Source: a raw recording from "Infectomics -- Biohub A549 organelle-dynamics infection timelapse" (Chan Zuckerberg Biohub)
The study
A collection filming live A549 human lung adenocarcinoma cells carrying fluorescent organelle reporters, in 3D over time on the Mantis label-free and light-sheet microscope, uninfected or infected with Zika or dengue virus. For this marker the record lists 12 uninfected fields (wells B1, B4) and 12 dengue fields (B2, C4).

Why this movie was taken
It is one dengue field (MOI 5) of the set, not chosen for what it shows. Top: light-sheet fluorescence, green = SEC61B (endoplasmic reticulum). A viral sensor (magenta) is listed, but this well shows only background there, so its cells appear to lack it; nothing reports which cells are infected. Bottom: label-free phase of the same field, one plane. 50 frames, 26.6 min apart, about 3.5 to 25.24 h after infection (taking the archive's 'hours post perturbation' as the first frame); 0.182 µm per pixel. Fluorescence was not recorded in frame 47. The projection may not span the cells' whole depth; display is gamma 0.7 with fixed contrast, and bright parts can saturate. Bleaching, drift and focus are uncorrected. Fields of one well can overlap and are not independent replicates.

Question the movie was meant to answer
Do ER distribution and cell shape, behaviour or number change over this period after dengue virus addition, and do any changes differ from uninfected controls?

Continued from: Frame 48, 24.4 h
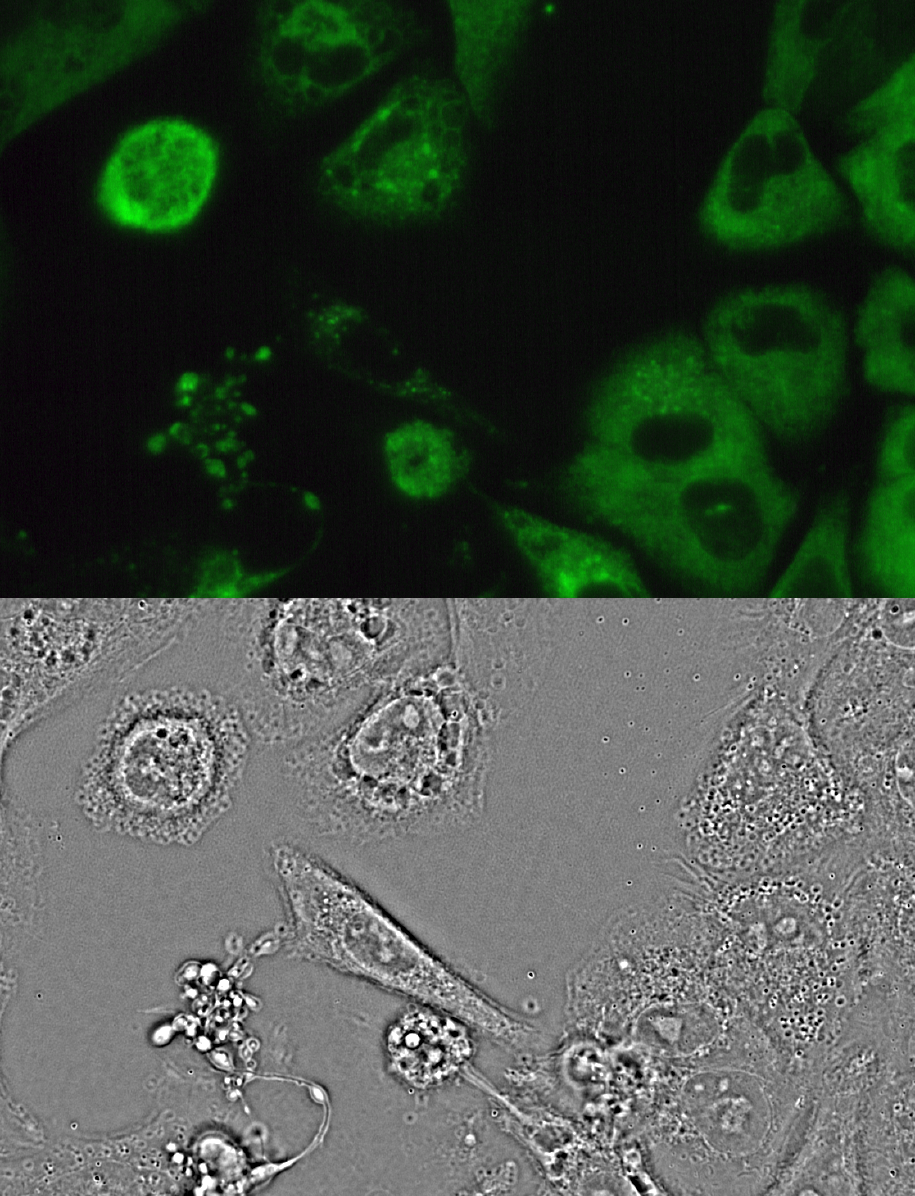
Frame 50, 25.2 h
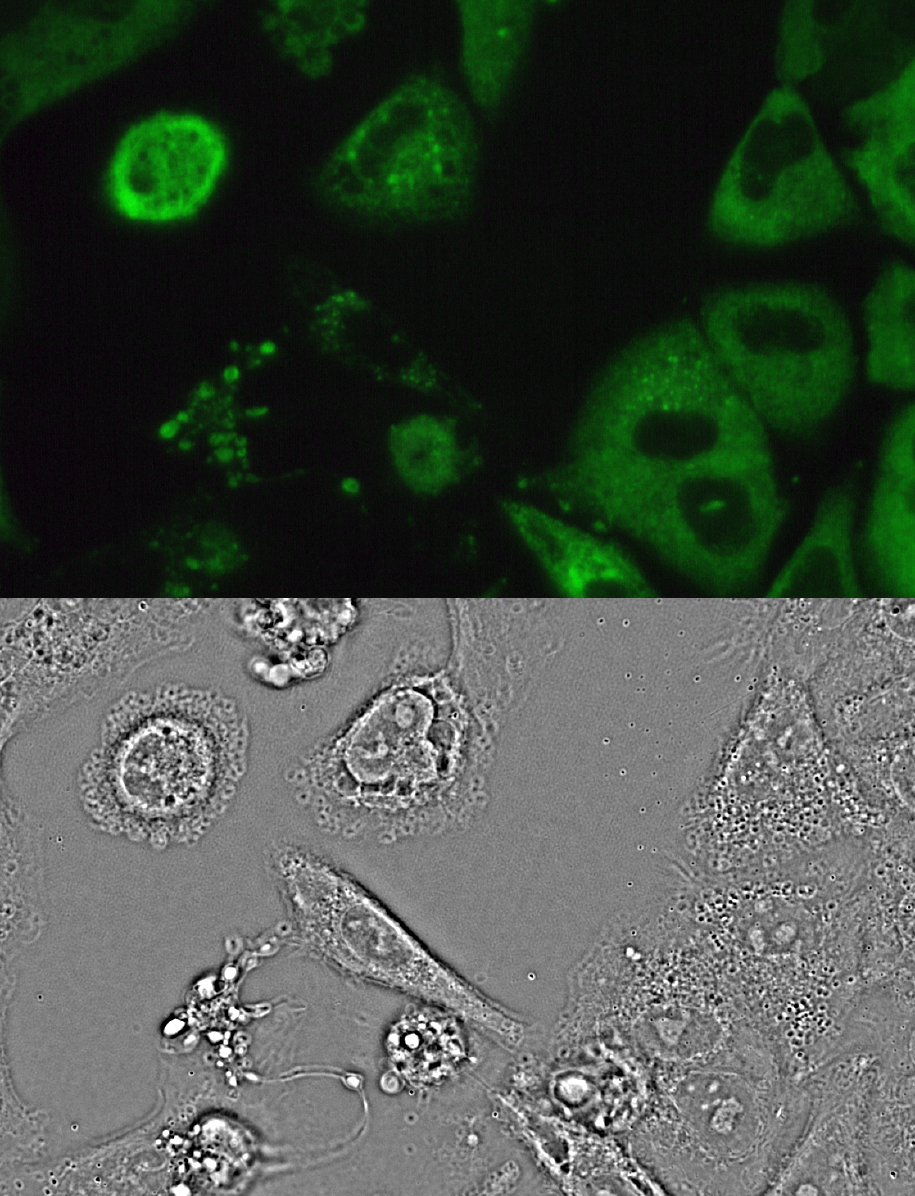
Death now reaches a vacuolated cell. The upper cell of the upper pair is flat at 24.4 h, contracted with retraction fibres at 24.8 h and a blebbing mass with ER-filled lobes by 25.2 h. That speed again suggests apoptosis, and vacuolation came first here, though earlier deaths showed little of it. Its lower partner stays spread, but its nucleus becomes deeply indented where vacuoles press on it, and its round ER-walled holes grow less distinct, perhaps as vacuoles collapse or shift out of focus.

The body at the stalk's lower end loses its strong SEC61B signal, leaving dim puncta, which supports a dying cell whose ER is fragmenting. The spherical remnant dims too, probably through membrane loss or degradation.

Most right-hand cells keep even ER and clear nuclear rims, but the cell above the streaked daughter now carries a cluster of bright SEC61B puncta beside its nucleus, perhaps ER whorls, aggregates or ER being degraded. The compact bright cell keeps its skirt. By 25 h, deaths and vacuolation are clear but patchy. Three uninfected fields from one well show neither by this time and keep filling with cells, which strengthens the case for dengue; without an infection readout it remains unproven for any single cell.

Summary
SEC61B marks the ER, the membrane network that makes secretory proteins and wraps the nucleus, and on which dengue depends for replication. From 3.5 to about 18 h, these A549 cells keep a broadly ordinary ER that follows cell shape as they ruffle, polarise and turn their nuclei. Three cells divide. One at the right edge pulls in at 7.9 h and has become two by 8.4 h. The second rounds at 8.8 h and leaves two daughters by 9.3 h. The third holds ER away from a probable metaphase plate at 14.6 h, separates by 15.0 h, and its daughters have ER-rimmed nuclei by 15.5 h.

Damage then appears in patches. Apoptosis-like contraction and blebbing begin in the lower left cluster at 18.6 h, reach its outer cell by 20.4 h and the right-hand cluster's outermost cell by 20.8 h. From 21 to 22 h, vacuoles squeeze ER into thin walls in the upper pair, and one of those cells is blebbing by 25.2 h. Most right-hand cells stay spread, with even ER and clear nuclear rims, though one gathers bright SEC61B puncta by 24 to 25 h.

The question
Cell shape, behaviour and local number do change: divisions add cells (8.4, 9.3, 15.0 h), while later deaths empty most of the lower left cluster (18.6 to 25.2 h). ER distribution changes lastingly only in some cells, through vacuolation from about 22 h, puncta, and fragmentation in dying cells. Several living cells also gather ER beside the nucleus and release it again; the streaked daughter builds its mass from about 13 h and loses it within one interval, between 19.0 and 19.5 h. Because an uninfected cell also packs ER into its nuclear dent, this is weak evidence of viral remodelling.

The late death differs from controls. In three fields of one uninfected well no cluster breaks up; rounded cells mostly divide and respread, and one dead remnant drifts in early. The area covered by SEC61B-bearing cells falls here from 45 to 35% of the field, but rises in the uninfected fields (from 55-78% to 71-83%). A second field of this dengue well and one from another dengue well also show blebbing deaths, by about 18 h and 15.5 h. No vacuolated cell like the upper pair's was seen in the uninfected fields. Dimming is mostly shared: median cell brightness falls 44% here and 29 to 37% in controls, so bleaching explains much of it, and the remainder is too small and too dependent on cell thickness to call ER loss. The movie still cannot say which cells are infected, and the wells, not the fields, are the independent samples. In other work, dengue-infected A549 cells show ER-stress signalling by 24 h (PMC2045667), which fits the timing without proving the cause.

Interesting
1. Neighbouring cells die close together (18.6 to 20.8 h), while the dim-ER cell among them survives. Shared infection, shared lineage or local death signals could explain this. The clustering is clear here, but its cause is a guess. Lineage tracking, a caspase reporter and dengue NS3 or E staining across dengue and control fields would test it.

2. Vacuoles dent the nucleus of the upper pair's lower cell, and its vacuolated partner dies by 25.2 h. This could be a route to death, perhaps through ER dilation, as reported for Zika (PMC6971992), or swollen endosomes. I am confident of the vacuoles but not of their identity or role. Luminal ER, LAMP1 and dextran markers, with fixed-cell electron microscopy, would distinguish these.

3. A SEC61B streak crosses a dividing cell's nucleus, reappears in its larger daughter and stays in that nucleus from 10.2 h to the end at 25.2 h. It may be a nuclear envelope fold that re-forms after mitosis. Its 15-hour persistence makes passing ER unlikely, but a stable overlying fold could look similar. Lamin labelling with confocal sections, in uninfected cells too, would test it.

